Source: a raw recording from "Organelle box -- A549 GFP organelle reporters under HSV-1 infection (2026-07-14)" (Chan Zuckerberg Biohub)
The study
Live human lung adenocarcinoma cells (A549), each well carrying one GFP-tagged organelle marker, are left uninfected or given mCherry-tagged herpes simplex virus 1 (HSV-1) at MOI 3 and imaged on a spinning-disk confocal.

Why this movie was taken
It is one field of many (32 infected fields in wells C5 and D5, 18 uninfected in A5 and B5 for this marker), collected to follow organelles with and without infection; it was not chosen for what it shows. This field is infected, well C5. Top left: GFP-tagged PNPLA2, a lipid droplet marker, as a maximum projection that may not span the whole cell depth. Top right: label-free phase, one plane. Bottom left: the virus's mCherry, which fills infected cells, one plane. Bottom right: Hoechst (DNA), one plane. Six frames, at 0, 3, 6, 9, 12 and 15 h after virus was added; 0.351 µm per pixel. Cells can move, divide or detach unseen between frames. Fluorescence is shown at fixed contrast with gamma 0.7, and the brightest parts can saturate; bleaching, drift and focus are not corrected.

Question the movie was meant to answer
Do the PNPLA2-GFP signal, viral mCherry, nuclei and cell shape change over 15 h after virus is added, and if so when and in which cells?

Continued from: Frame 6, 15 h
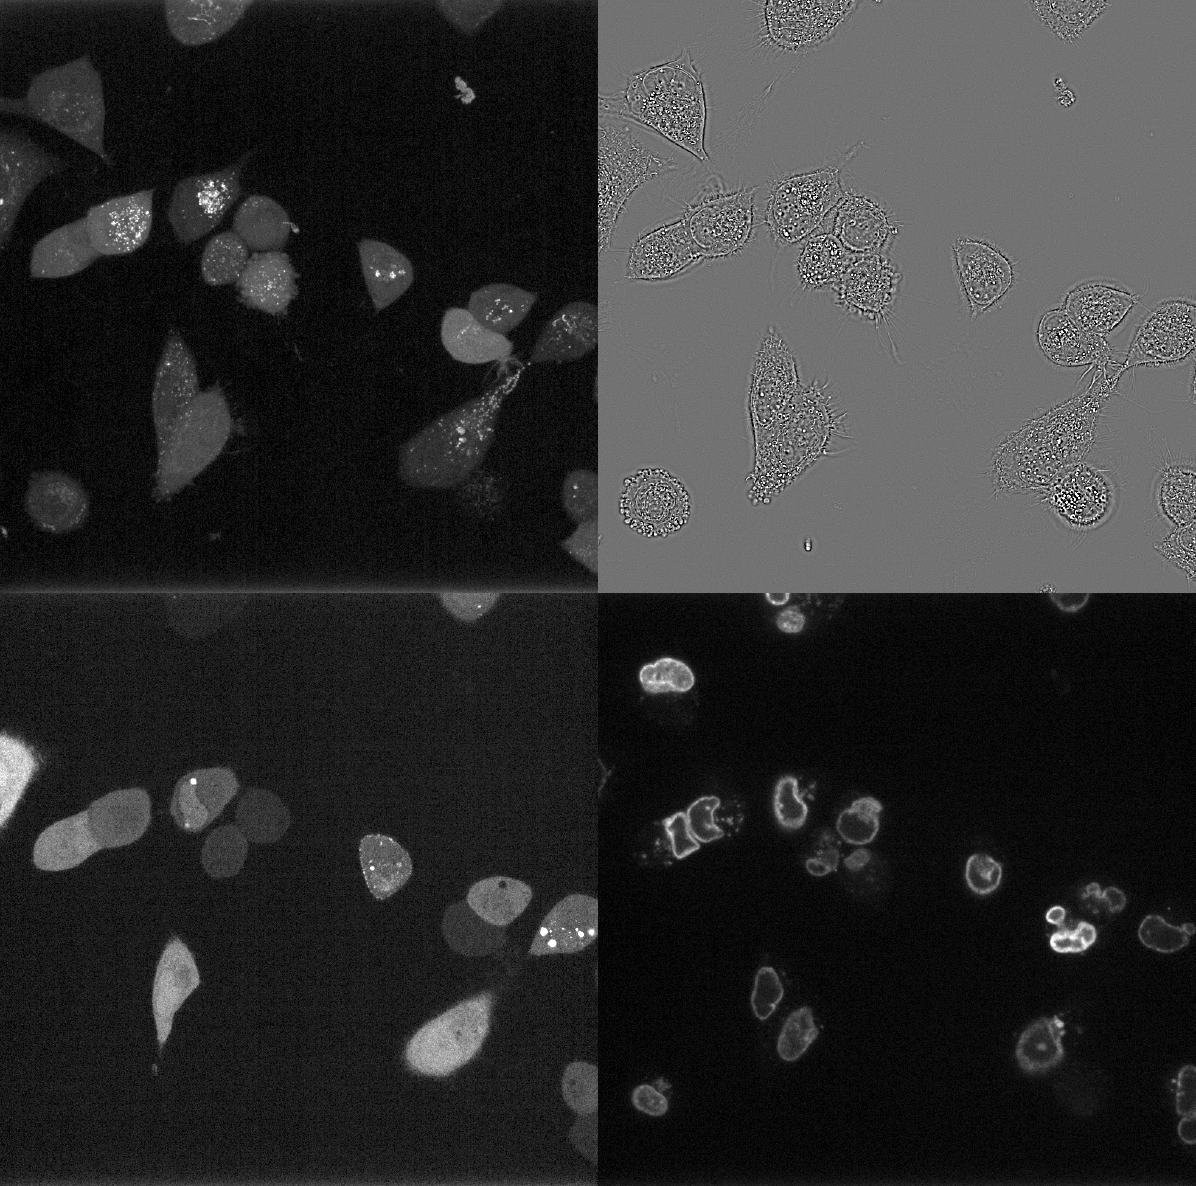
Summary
HSV-1 delivers its DNA to the nucleus, replicates there in compartments that displace host chromatin, and accumulates the mCherry-tagged product as expression proceeds. PNPLA2-GFP shows where this lipase sits: on puncta, probably lipid droplets, and in a diffuse pool.

At 3 h only the upper-edge cell was faintly mCherry-positive, although cells were already drawing in their edges. At 6 h that cell and the teardrop cell were clearly positive and two more barely so. By 9 h signal had reached several clusters, and more cells became positive at 12 and 15 h. This asynchrony probably reflects differences in viral dose and host response, with later spread possible; onset in Vero cells also varies by more than 3 h (PMC5671993). Nuclei of infected cells increasingly showed a DNA rim and dim interior, consistent with replication compartments, in a few cases before detectable mCherry. Cell cover fell from about 45% of the field to 19%, through contraction and some cells leaving, yet several cells re-extended, and the infected cells followed were still present at 15 h. PNPLA2 stayed on puncta, which became fewer, and clustered in some infected cells. The cell blebbed at 0 h was probably not dying: its nucleus enlarged and it persisted, mCherry-negative.

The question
This movie answers the question partly. Viral onset is resolved to within 3 h per cell: none at 0 h, one faint cell at 3 h, then more at each time point. Nuclear rimming accompanies or precedes mCherry; strongly rimmed nuclei rose from 1 of 12 measurable at 0 h to 7 of 11 at 9 h, against at most 3 per frame (of 14–24 nuclei) in three uninfected fields. Cell shape changes from 3 h, and cover falls fastest over the first 9 h. All three infected fields checked lost cover, while the three uninfected fields gained it (57–77% to 82–96%) as cells spread and divided. Field-wide contraction is therefore probably linked to infection, although individual mCherry-negative cells contract too and some changes reverse. PNPLA2 puncta fall by about 70% in number across the field as cells shrink and leave, but their share of the GFP light changes little (3.5% to 2.9%), and it falls at least as much in the uninfected fields. No infection-specific loss of lipase from puncta is shown. Clustering in single cells is not yet attributable to infection, and GFP is uncorrected for bleaching and focus.

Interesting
1. Chromatin rimming precedes visible mCherry in the central cell (6 versus 9 h) and possibly the teardrop (3 versus 6 h); in the triangular, slender and puncta-rich cells a clear rim and the first mCherry share a frame. DNA replication may outrun reporter accumulation. Moderately sure for the central cell; test with ICP8 staining, a viral polymerase inhibitor and faster imaging.

2. PNPLA2 puncta become fewer in the triangular cell (about 38 at 0 h to 9 at 15 h), with a few large ones left, and mass beside the nucleus in a central cell at 15 h. Droplets may fuse, be consumed, or move on microtubules altered by infection; HSV-1 ICP0 dismantles microtubules in Vero cells (PMC2882321). Low to moderate confidence, since rounding crowds droplets in a projection and small puncta fade in uninfected fields too. A neutral-lipid dye, volume imaging, nocodazole and matched uninfected cells would separate these.

3. In that central cell, mCherry is about 1.4 to 1.6 times stronger over the nucleus from 9 h, with bright foci at its margin. A milder excess appears in other infected cells. The foci do not obviously overlap PNPLA2, though the planes differ. They could be viral assemblies or degradative compartments. Nuclear enrichment is fairly likely; the foci's identity is unknown. Capsid, trans-Golgi and LAMP1 staining would test it.

